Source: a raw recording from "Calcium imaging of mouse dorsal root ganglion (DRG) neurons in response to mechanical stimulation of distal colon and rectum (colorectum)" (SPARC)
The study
The authors image calcium in mouse dorsal root ganglia (DRGs) kept ex vivo with the colorectum attached, to test how colorectal sensory neurons respond to mechanical and chemical stimuli and where in the ganglia they lie.

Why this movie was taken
It is one of many recordings collected to map responsive neurons across ganglia, not chosen for its content. It shows a T12 ganglion of mouse 20201006 (saline group; sex and age not given). VGLUT2 sensory neurons express GCaMP6f (brighter when calcium rises); widefield. The stimulus, known only from the file name, is graded colorectal distension (steps from 15 to 60 mmHg); onset times are not recorded. Only a small share of a ganglion's neurons serve the colon. Left: fluorescence as deposited, reduced in size. Right: the same field, aligned, showing each spot's rise over baseline relative to its surroundings (black none, white 5%), lightly smoothed in space and time. It hides field-wide changes; focus shifts, movement or debris can light it up, and moving rings or crescents are probably dust. 175 frames, one in 7 of 1225, so brief events can be missed. No time stamps or scale; complete recordings in this series last about 30 to 35 s.

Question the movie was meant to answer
Do any neurons in this ganglion change their calcium signal during colorectal distension, and if so, which and when?

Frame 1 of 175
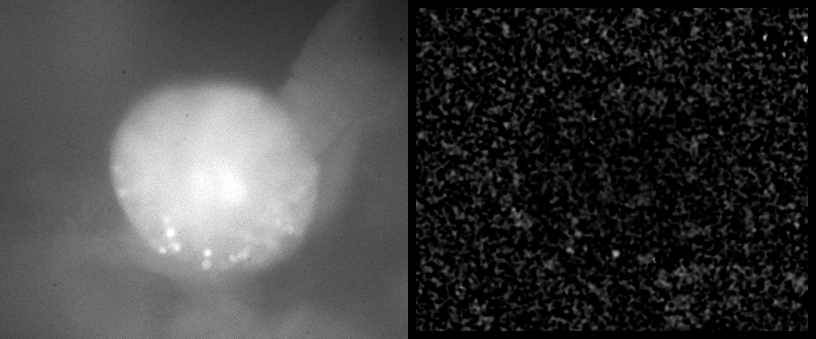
This T12 dorsal root ganglion holds the cell bodies of sensory neurons whose axons run from peripheral tissue to the spinal cord. A small share of them innervate the colorectum, where distension stretches the wall and opens mechanically gated channels in their endings. Spikes then travel up the axon, and when they invade the soma, calcium enters through voltage-gated channels and GCaMP6f in the VGLUT2 neurons brightens. The graded steps, known only from the file name, should ask which somata are recruited and whether any need stronger, possibly noxious, pressure.

At the start the ganglion looks largely quiet. It glows diffusely as a rounded mass joined to a dimmer band, probably its nerve or root, because widefield light pools resting GCaMP6f and autofluorescence from many layers of cells. About a dozen compact bright spots along one margin are probably superficial somata with high resting calcium or strong expression, though stressed or autofluorescent cells would look similar. The change map is mostly noise, but a few of these spots sit faintly above baseline, one most clearly. That could be low ongoing activity, a decaying transient, or early bleaching or slight focus drift acting on bright cells; one frame cannot show a response to distension.

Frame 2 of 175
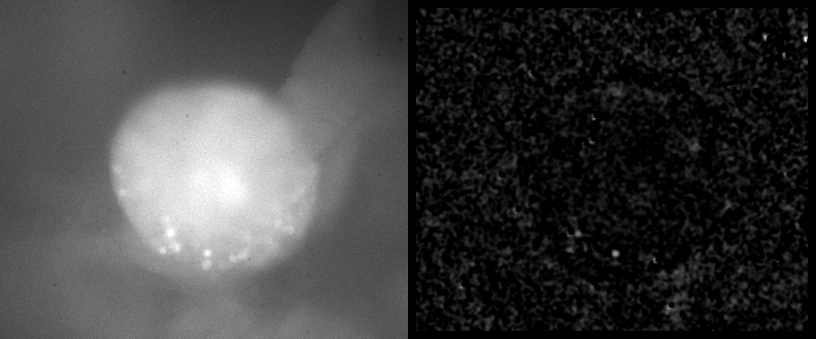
The ganglion stays quiet over this interval, and no new neuron raises its calcium. The bright somata along the margin look the same in the fluorescence, and the general drop in speckle on the change map is noise averaging out, not calcium falling across the ganglion.

One marginal soma still sits slightly above its baseline, with one or two fainter neighbours, so the signal noted earlier is probably not random noise. That still does not make it a response. If this recording runs the usual 30 to 35 s, only about 0.2 s has passed, and calcium in a sensory neuron's large soma usually clears more slowly than that. A decaying transient, steady low-rate firing, or slight bleaching or focus drift in a bright cell would therefore all look alike here. A slow fall would not by itself separate decay from bleaching, but a fresh, sharp rise in this cell alone would point to spiking.

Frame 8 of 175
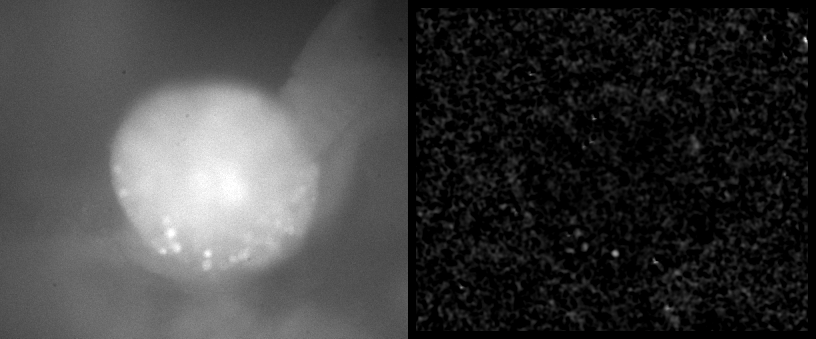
The ganglion stays quiet for roughly another second, if the recording has the usual length. No soma shows a fresh calcium rise, so there is still no sign of a colonic afferent being recruited, whether because distension has not begun or because none of the visible neurons respond to it.

The marginal soma holds its small elevation with no clear rise or fall, while its fainter neighbours only flicker near the noise. This steadiness weakens the idea of a single brief transient caught while decaying, since GCaMP6f would probably have dimmed noticeably by now. A slowly clearing calcium load, steady low-rate firing, or slow bleaching or focus drift all remain possible. A faint patch just inside the ganglion near the junction with the nerve also persists. It is compact, about a third wider than a sharply focused soma, and already present while the tissue is nearly still, so a deeper, blurred neuron with raised calcium is more likely than displacement of the ganglion's edge.

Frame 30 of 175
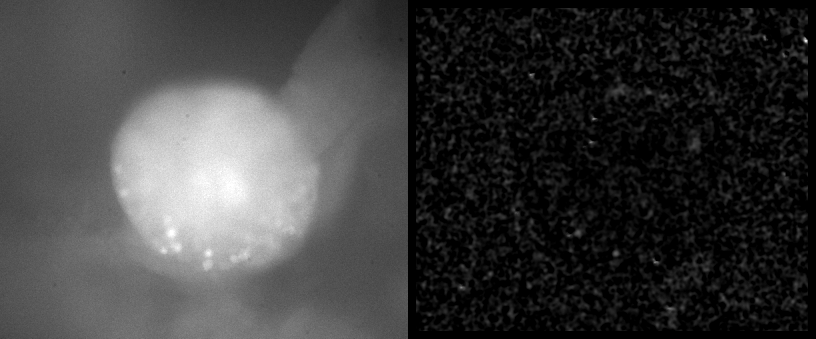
The first distension step probably begins near the start of this interval, yet no visible neuron reports it. The ganglion slides abruptly by about 0.5% of its width at about frame 9 and stays displaced to the end, roughly 4 s later if the recording has the usual length. Two other recordings of this ganglion shift at the same moment, so the pull follows the protocol; stretching colon probably tugs the ganglion through its nerve. No soma makes a sharp, lasting calcium rise. That is not surprising at low pressure, since few T12 neurons are likely to serve the colon and deeper ones are blurred.

The marginal soma ends nearer the noise than it began. Much of its drop falls as the tissue moves, and a neighbouring soma dips with it, so movement or a focus change, on top of bleaching, explains the sag better than a fall in firing. Its late flicker is too small and short to count as a transient.

The patch near the nerve junction keeps its strength through the shift. That argues against displacement as its cause and leaves a blurred neuron with steadily raised calcium, perhaps from ongoing firing. It does not rise with the step, so it is not a distension response here.

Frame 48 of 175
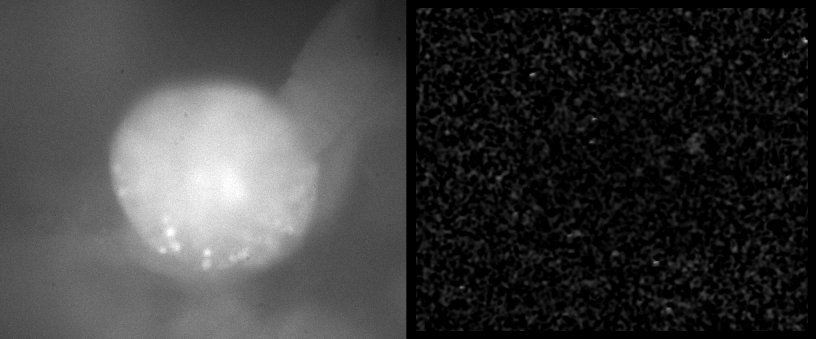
The colon is probably released and then distended a second time, and still no neuron shows the sharp rise expected when a burst of spikes invades the soma. The ganglion springs back at about frame 32, rests for 1.5 s or so, and is displaced again from frame 40, if the recording has the usual length. Two other recordings of this ganglion repeat these moves within a frame, so they mark the stimulus well. No marginal soma brightens as the second pull begins.

A soft, roughly soma-sized patch on the flank opposite the nerve builds slowly, is clearest around frames 37 to 41, and is gone by about frame 45. A deeper, blurred neuron firing weakly could look like this. However, its rise is under 1%, and it peaks mainly during the pause and fades just after the second pull starts, opposite to a neuron driven by sustained stretch. Shifted background glow is an alternative; only a repeat with later steps would make it a candidate.

The marginal soma and its neighbours continue their slow sag. The patch near the nerve junction dims and recovers a little but ignores both moves, which again fits a blurred neuron with steady calcium better than movement.

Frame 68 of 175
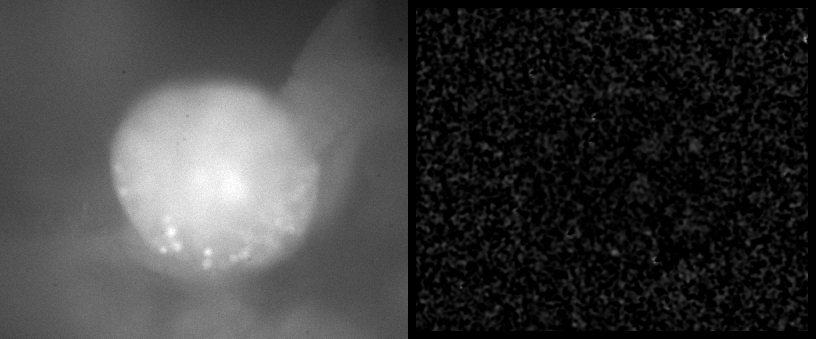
The second distension step probably lasts through most of this interval, and no neuron makes a clear calcium transient during it. The ganglion stays displaced until about frame 65, roughly 5 s after the pull began if the recording has the usual length, then recoils. The bright marginal somata give no sign of fresh spiking under load, and the weak patch on the flank opposite the nerve does not return.

The patch near the nerve junction brightens slightly early on, weakens and partly recovers, but stays raised throughout and shows no jump with the pull or the release. A blurred, deeper neuron with steady calcium remains its best explanation, and its steadiness argues against a distension response.

By the end, two very faint, broad patches lie deeper inside the ganglion. The one nearer the nerve is present weakly through much of the step, so a deep neuron responding to it is conceivable, though its rise is only about 0.3%. The one near the brightest interior appears mainly as the ganglion recoils, so moving uneven background glow is more likely there. Either would need to recur with a later step to count as calcium.

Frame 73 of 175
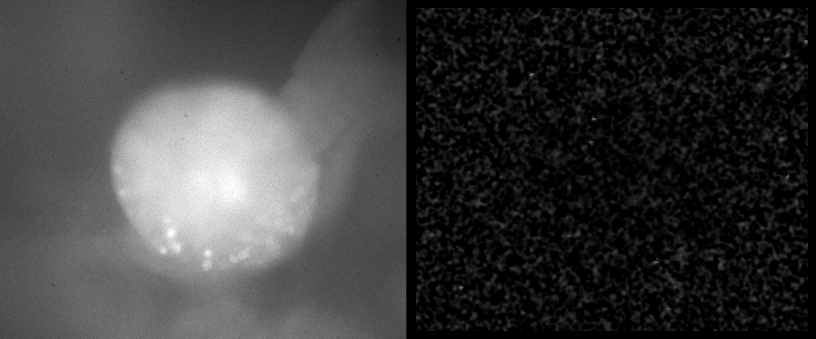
The ganglion rests after the second probable distension step and is pulled a third time at the very end; no neuron is recruited over this roughly 1 s, if the recording has the usual length. The deep patch near the brightest interior lingers while the tissue rests and fades as the new pull begins, and its fainter companion sinks as well. A signal that follows tissue position this closely fits uneven background glow better than calcium, although a weak deep neuron cannot be excluded. A comparably weak patch appears briefly toward the opposite flank and fades.

The patch near the nerve junction now loses about half its strength within about 1 s, the first clear change in a signal that had ignored two pulls and two releases. If it is a blurred neuron, its ongoing firing is probably slowing and its calcium clearing. A slow focus change is the alternative. Either way it falls between steps, so it is not a response to rising pressure.

The marginal somata brighten slightly while the tissue rests and weaken by the end, as cells moving through uneven light or focus would. Brief or weak firing in deep neurons could still be missed.

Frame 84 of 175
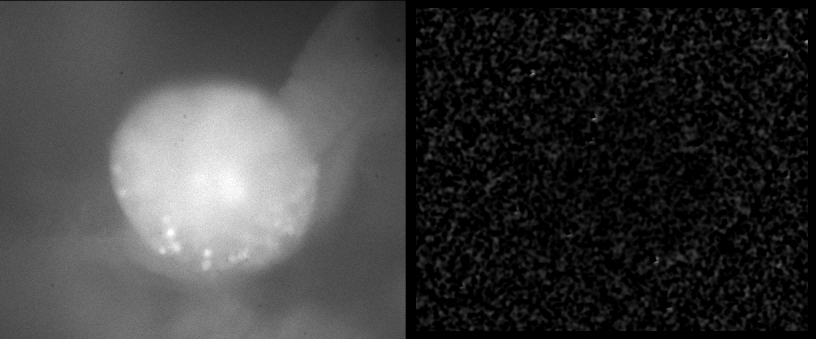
A third, larger pull holds the ganglion displaced throughout this interval of roughly 2 s, if the recording has the usual length, and no neuron is convincingly recruited. The same displacement occurs at this moment in two other recordings of this ganglion, so a stronger distension step is probably under way. The bright marginal somata do not rise with it, and the deep patches do not grow, which further weakens the idea that they were responses in out-of-focus neurons.

A small patch appears on the margin between groups of bright somata as the pull begins, and is clearest during its first 1 to 1.5 s. A neuron responding at step onset could look like this. However, the patch lies beside a dust mark on steep edge glow, no soma brightens there in the fluorescence, and its onset coincides with the movement, so displacement of the margin is at least as likely. The other sharp points are much smaller than a soma and match dark dust specks.

The patch near the nerve junction rebounds partly just after the pull, then weakens again. The rebound is small, and a brief return of firing cannot be told from a focus change.

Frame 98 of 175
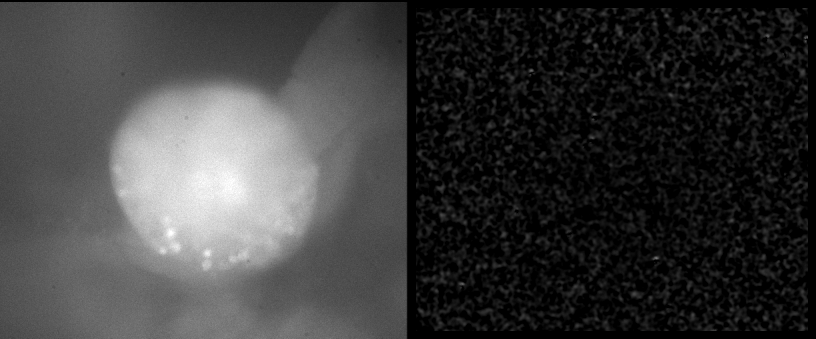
The third probable distension step continues until nearly the end of this interval, roughly 2 to 3 s if the recording has the usual length, and still no neuron is convincingly recruited. The ganglion stays displaced and starts to recoil only at about frame 98. The marginal somata do not brighten under this sustained pull, so nothing suggests a burst of spikes reaching their cell bodies.

The patch near the nerve junction sinks to the noise by the end. It had been raised from the start and faded over about 6 s, which fits ongoing firing that stopped in a blurred neuron, or a slow focus change. Distension silencing it would be a guess, since it ignored two earlier steps.

The patch on the margin flickers weakly while the tissue is displaced and goes as it recoils, which favours movement over calcium. The sharp point beside the marginal somata is now better explained as dust: it changes from a crescent to a short dash without filling a soma, while dark specks slide relative to the ganglion.

A strong, widespread response to this pressure is therefore unlikely, but unresponsive neurons in view or weak firing in blurred deep somata remain possible.

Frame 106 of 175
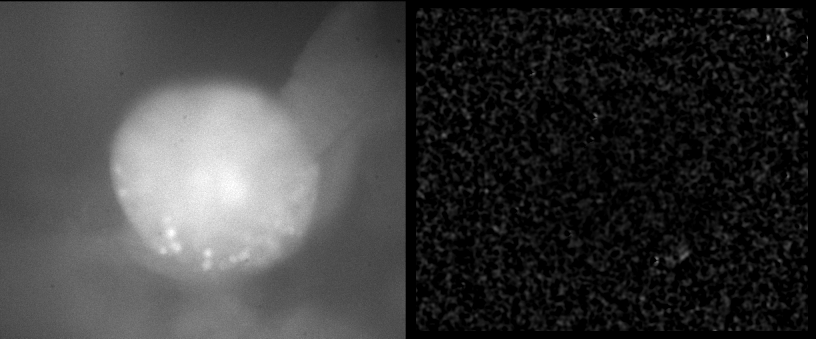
The ganglion rests for a little over 1 s and is then pulled a fourth time at about frame 105, if the recording has the usual length. Two other recordings of this ganglion are displaced within a frame of this moment, so the highest distension pressure probably starts here. A calcium rise now would be of special interest, since some colonic afferents fire only at noxious pressures.

A soft patch does appear on the margin between the two groups of bright somata within about 0.4 s of the pull. A fast onset at one place could mean spikes invading a slightly blurred soma. However, a patch came up at nearly the same place with the previous pull, it is elongated along the margin rather than round, and dust marks change from dashes to paired specks or crescents at the same moment. The steep glow at the ganglion's edge, moved by the pull, is therefore the better explanation. No soma clearly brightens there in the fluorescence, and the bright marginal somata show no matching rise.

Compact growth followed by slow decay would favour calcium; changes that follow the tissue's position would favour movement.

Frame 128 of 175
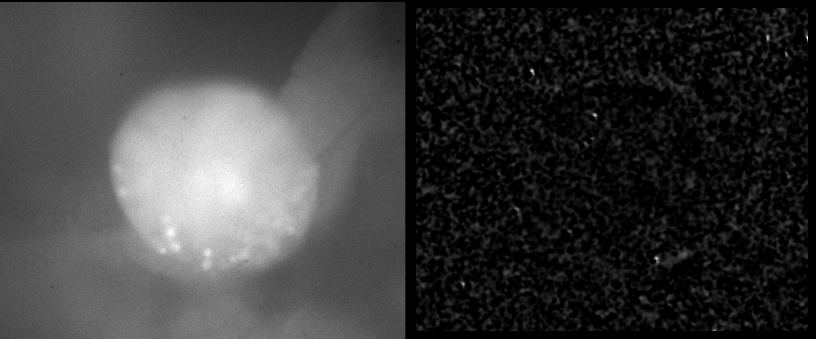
The ganglion is held at its largest displacement throughout this interval of roughly 4 s, if the recording has the usual length, and no neuron is convincingly recruited. If this pull marks the highest distension pressure, none of the somata in focus answers even to a probably noxious stretch. The marginal site does not develop into a calcium response: it is gone almost at once, then returns and weakens more than once, ending as a streak along the ganglion's margin rather than a filled soma. Calcium in a strongly firing soma would probably rise and then clear smoothly from one compact place.

Movement or a focus change explains it better. The streak is several times longer than it is wide, a faint arc forms along the ganglion's opposite edge, and several dust points sharpen, including the one beside the streak. The bright marginal somata nearby look slightly softer and dimmer, with no rise of their own.

Bath flow or drift would not be expected to hold the tissue for seconds at the same point of separate recordings, as happens here. Distension tugging the ganglion through its attached nerve is therefore the likely cause, and the motion gives an approximate time for the stimulus.

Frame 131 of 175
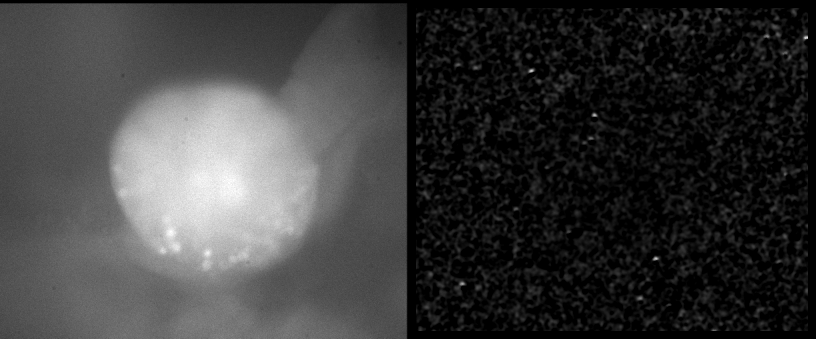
The ganglion recoils from its fourth pull, and no neuron raises its calcium over this 0.6 s or so, if the recording has the usual length. The displacement lasted about 25 frames, close to 5 s, the duration of each distension step in an earlier study using this type of preparation (PMC6513768), and two other recordings of this ganglion recoil at the same frame. The end of the strongest distension step is therefore the likely cause. No neuron answers the release with a burst of its own.

As the tissue moves back, the streak along the margin and the arc on the opposite edge fade together within about 0.4 s, while several dust marks flatten into short dashes. In the fluorescence, the small somata beside the streak look slightly crisper again, with no rise of their own above the noise.

Separate neurons would be unlikely to clear calcium in step with each other and with the dust, so this strengthens movement or a brief focus change as the cause and further weakens the marginal site as a responder.

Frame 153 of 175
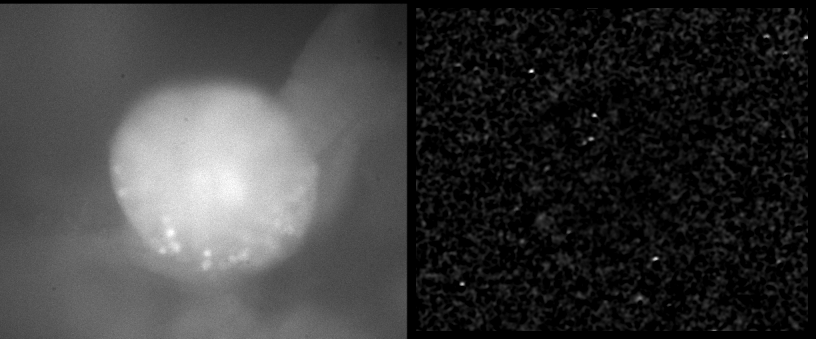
The ganglion is no longer pulled over this interval of about 4 s, if the recording has the usual length, and no neuron is convincingly recruited. After settling in the first second it stays near one place, slightly offset from where it began, so the distension series is probably over. The bright marginal somata show no rise above the noise, so they give no sign of continued firing after the strongest step.

Two weak patches come and go along the ganglion's edge. The first, broad and grainy, flickers on the margin away from the marginal somata and is gone by the end. The second, roughly soma-sized, builds faintly over the last second and is clear at the end beside one cluster of those somata. A blurred neuron beginning to fill with calcium could look like this, but the patch is very faint, no soma visibly brightens there, and it sits where background glow is steep. No abrupt shift accompanies it, so a slow change of focus or of the ganglion's outline is the likelier artefact.

Only growth at this fixed spot followed by slow decay would make it a candidate, and little of the recording remains to show it.

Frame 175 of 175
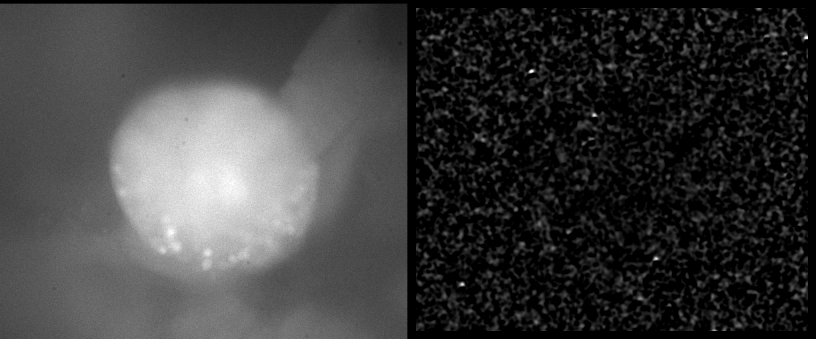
The ganglion ends the recording at rest, with no neuron convincingly recruited over this last interval of roughly 4 s, if the recording has the usual length. The patch beside the marginal somata waxes and wanes but does not go away: it stays about 1% above its earlier level, stretched along the margin, and is still visible just before the end. A blurred neuron that starts firing after distension could do this, but the glow just outside the margin dims at the same time and no soma stands out, so a slow change of focus or outline is at least as likely. The coarser speckle in the last frame is probably reduced smoothing at the end of the recording, not ganglion-wide activity.

So for this T12 ganglion, no soma in focus shows a rise that could be assigned to distension, although four pulls on the tissue suggest that the colon was distended. Colonic somata are few here: earlier tracing places them in T13 to L1 and L5 to S1 ganglia (PMC6513768). Two other recordings of this ganglion, probably at other depths, do contain neurons with clear calcium rises of several percent. The quiet here therefore reflects the cells in focus, not the whole ganglion.

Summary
In this T12 ganglion, sensory neurons that serve the colorectum should fire when distension opens mechanically gated channels in their endings. Spikes that invade the soma would let calcium in and brighten GCaMP6f. No soma in focus did this convincingly. Times assume the usual 30 to 35 s recording.

The ganglion itself was pulled aside four times, at about frames 9 to 31, 40 to 65, 73 to 97 and 105 to 129 (each about 5 s), and recoiled between pulls. Two other recordings of this ganglion show the same pulls within a frame, growing toward the last, so they probably mark the four distension steps.

The bright marginal somata, probably superficial, sagged slowly by about 1 to 3%, with bleaching and changing focus, and none rose with a pull. A soma-sized patch near the nerve junction was raised from the start, ignored the first two pulls, and faded between about frames 66 and 99; it is probably a blurred neuron with ongoing activity, not a responder. A weak flank patch peaked near frame 39, in a pause. A marginal streak came with the third and fourth pulls, and movement explains it best. A faint marginal patch from about frame 148 lasted to the end.

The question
No neuron in focus shows a calcium change that can be assigned to distension, so there is no responder to name. The movie answers the question partly: it argues against a strong, sustained response in the superficial somata during four probable steps, but not against weak, brief or deep ones.

Frames 30, 48, 84 and 106 to 128 show the marginal somata without a rise while the tissue is pulled; frames 5, 55 and 100 show the junction patch raised and then gone. The other two recordings, probably at other depths, contain neurons with clear rises of several percent, so quiet in this plane does not mean a quiet ganglion. The map hides field-wide changes, one frame in seven is shown, and pressure is inferred from movement, not recorded.

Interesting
1. The ganglion moves in four held pulls that repeat across recordings. Distension tugging it through the nerve is very likely, since the steps are computer-controlled and last 5 s in an earlier study of this type (PMC6513768). Spontaneous contraction fits poorly: it would not keep the same timing, and that study's bath contained nifedipine. Synchronised pressure and motion traces and a sham distension would settle it.

2. A patch near the nerve junction stays raised for about 13 s, then fades over about 6 s. It could be a blurred neuron whose ongoing firing stops, and another recording has active neurons close to the same place; slow focus drift is the alternative. Confidence is moderate that it is a neuron, low on why it fades. Refocusing on it, with repeats without distension and with tetrodotoxin, would test this.

3. The bright somata gather along one margin and do not respond. They could have high resting calcium, strong expression, damage or autofluorescence, or simply be the cells in focus. The grouping is clear, the cause unknown. Focal stacks, a viability dye, calcium-insensitive excitation and high potassium at the end would help separate these.

